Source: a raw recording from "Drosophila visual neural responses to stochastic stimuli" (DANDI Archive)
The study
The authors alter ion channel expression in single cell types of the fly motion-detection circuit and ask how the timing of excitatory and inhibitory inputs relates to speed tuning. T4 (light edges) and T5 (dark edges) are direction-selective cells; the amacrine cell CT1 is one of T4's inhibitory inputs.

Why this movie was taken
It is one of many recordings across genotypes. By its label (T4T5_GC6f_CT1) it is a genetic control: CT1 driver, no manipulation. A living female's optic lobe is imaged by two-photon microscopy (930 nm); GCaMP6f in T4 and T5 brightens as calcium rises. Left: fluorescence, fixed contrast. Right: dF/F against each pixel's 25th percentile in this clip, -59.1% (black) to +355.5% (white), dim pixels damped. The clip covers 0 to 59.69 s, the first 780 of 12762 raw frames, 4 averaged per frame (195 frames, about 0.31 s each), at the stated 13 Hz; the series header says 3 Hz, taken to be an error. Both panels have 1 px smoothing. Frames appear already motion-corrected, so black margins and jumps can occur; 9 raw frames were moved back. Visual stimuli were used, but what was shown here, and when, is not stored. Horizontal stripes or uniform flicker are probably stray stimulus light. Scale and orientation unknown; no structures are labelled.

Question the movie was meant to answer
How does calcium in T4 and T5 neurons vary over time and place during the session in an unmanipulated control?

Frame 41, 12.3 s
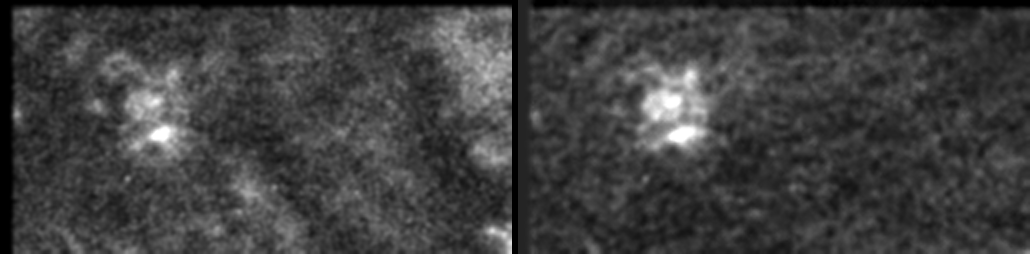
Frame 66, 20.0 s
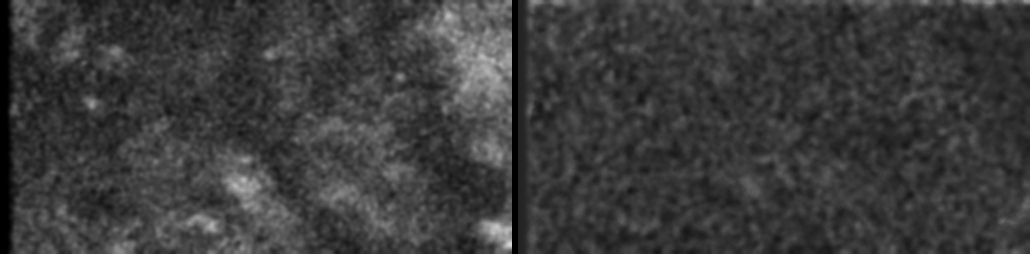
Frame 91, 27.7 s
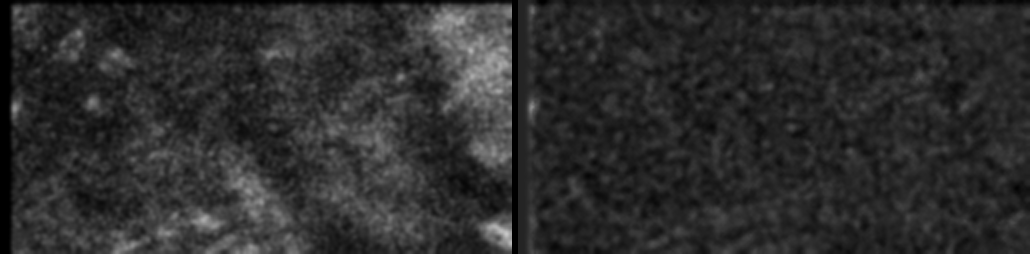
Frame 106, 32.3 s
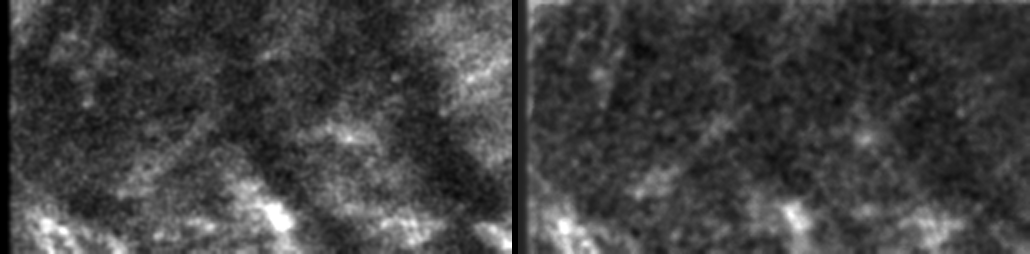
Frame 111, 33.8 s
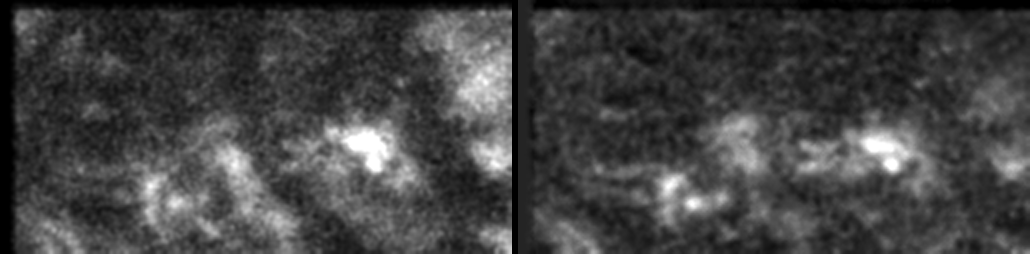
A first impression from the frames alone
Response times fit a hidden 12 s light/dark clock in which the edge reverses direction between pairs. Seen: background light steps up at about 8, 32 and 56 s, 24 s apart. Mid-sweep times are about 12.3 and 24.3 s (inward from the spot-side margin) and about 34.5 and 46.5 s (outward), so each same-direction pair is about 12 s apart. The gap across the reversal is only about 10 s. Inference: if epochs start every 12 s at 8, 20, 32 and 44 s, the inward sweeps lag onset by about 4.3 s and the outward sweeps by about 2.5 s. A constant-speed edge that takes 6-7 s to cross the screen, first one way and then back, would reach the same receptive fields late and then early. The light creeping up from 32 to about 38 s fits such a crossing. The unstored stimulus may therefore be recoverable from the movie, with light and dark edges alternating. The 20 and 44 s onsets are inferred, and the light falls later and less sharply (about 21 and 48 s).

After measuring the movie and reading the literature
Leaked stimulus light reveals edges sweeping back and forth
In one fly recording, light leaking from the visual display and the order in which motion cells respond fit edges crossing the view about every 12 seconds, twice one way and then twice back; the light rhythm is clear in three of five other recordings and the reversal in two of them.

What cannot be tested comes first: there is no stimulus log, no code, and no data beyond 60 s, and the source paper could not be opened. The timetable is reconstructed, not read.

T4 and T5 neurons form a map of visual space, so a moving edge should activate them in order and a returning edge in reverse. In dark parts of the main movie, light rises at about 8, 32 and 56 s and falls from about 20 and 46 s. The same trace appears at zero lag in three of five other flies (r=0.97-0.98), weakly in a fourth (r=0.62) and not in the fifth, other5 (r=0.22). The shared part therefore comes from the rig, not the brain.

Calcium crosses the main field four times, down, down, up, up. Both same-direction pairs are about 12 s apart: 12.23 +/- 0.10 s over 24 rows and 12.34 +/- 0.22 s over 35. The gap across the reversal averages 9.86 s and varies with position. Rows reached late on the way in are reached early on the way back. Their lags add up to 6.91 +/- 0.19 and 7.48 +/- 0.09 s, although the raw interval varies by over 3 s. The mirror is approximate, with slopes of -1.28 and -1.18 rather than -1.

The reversal also appears in other5, where CT1 is blocked, and other6, a Mi4 control, making 3 of 6 movies. In the other three it is absent, weak or has too few points. It also depends on the window. When early activity after light onset is included, sweep 1 against sweep 3 in the main movie turns positive. That activity may be cells near the starting side or a brightness response; the movie cannot say which.

Light alone gives modest support. Ramp shapes agree within pairs better than between them, and mirroring suggests a 7.0-7.3 s crossing, but nearly symmetric ramps make this indecisive. Frame correction does not produce the tracks, since only one frame, in the fourth sweep, lost much of its area. Averaging limits timing to about 0.3 s.

The first reader's account therefore holds for this movie, and I put it at about 0.9: edges on a roughly 12 s clock, reversing between pairs. Edge polarity, speed, cell type and true direction are inferred. From 56 s the direction is unsettled.

This is the experimenters' stimulus showing through, and similar edge stimuli for T4/T5 are published (PMC8769539). The value is practical: timing missing from public files can be partly recovered. A 0.2-0.4 s later dark-edge response may only mean epochs slightly over 12 s.

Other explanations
1. Spontaneous brain waves with chance timing: about 2%. Against: light ramps shared by separate flies and 2 of 2 pairs at about 12.2-12.3 s.
2. Full-field brightness changes, with sweeps as delayed network activity: about 5%. For: activity within 0.5-2 s of light onset at the lower margin, and the sign flip when it is included; step-like onset in the main movie. Against: light ramps over 5-6 s, and the rows reverse order. Onset activity also fits receptive fields near the starting side, or a real brightness response.
3. Another reversing stimulus, such as a grating, bar or filled patch moving with the same timing: about 3%. Light that ramps, holds for about 6 s and then falls fits an edge best (inference).
4. Frame shifts, averaging or splicing: cannot explain the main tracks. Only frame 153 lost over 8% of its area (46%), in sweep 4; sweeps 1-3 are free of this. Averaging 4 raw frames limits timing to about 0.3 s, so row fits to 0.1 s lean on interpolation. other4 and other6 had many shifted raw frames.
5. Epoch slightly over 12 s rather than a later dark-edge response: open. Onsets 24.0 and 24.3 s apart cannot decide.

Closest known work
Nearest opened: PMC8769539 (passages). Same: GCaMP6f in T4/T5, full-contrast ON and OFF edges crossing the screen in four or eight directions to identify terminals, and receptive-field mapping with a shift (average 9.6 deg) for response delay. Differs: 20 deg/s edges, pseudo-random known order, axon terminals in the lobula plate. What is left as new is only that an unstored timetable can be read from leaked light and response order in these files.
PMC8371135 (opened, passages): stimulus timestamps saved with imaging data, stimulus light bandpass filtered.
PMC7899518 (opened, passages): stray light treated as contamination to subtract.
PMC13211874 (opened, passages): ON and OFF edges in eight directions in C2/C3, moving bars for T4/T5.
PMC7515906, PMC12488493 (search results only; not opened).

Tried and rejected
Piecewise-linear ramp fits failed in other5 and varied by up to about 2 s elsewhere. Wide-window pixel maps were mixed: in the main movie 8 v 32 rho=+0.48, 8 v 20 rho=-0.31 and 8 v 44 about 0, all against a simple reversal, while 20 v 32 = -0.70, 20 v 44 = -0.56 and 32 v 44 = +0.57 were for it. The narrower windows of a check were chosen after seeing the sweeps. Pixel-shuffled nulls there ignore spatial smoothness; spatial-shift nulls are harsher: in the main movie p is below 1/300 (1 v 3), 0.03 (2 v 3), 0.06 (2 v 4), 0.43 (1 v 4) and 0.31 (1 v 2). They have low power for smooth gradients. Windows identical for all epochs: main 2 v 3 and 2 v 4 stay negative throughout (r -0.54 to -0.87), but 1 v 3 is negative only at 1.8-6.5 s (-0.87); other5 3 v 4 falls to about 0 in two of three, and 1 v 4 is not significant in any movie. The 56 s direction test was inconclusive. Threshold onsets in other movies scatter by 1-3 s.

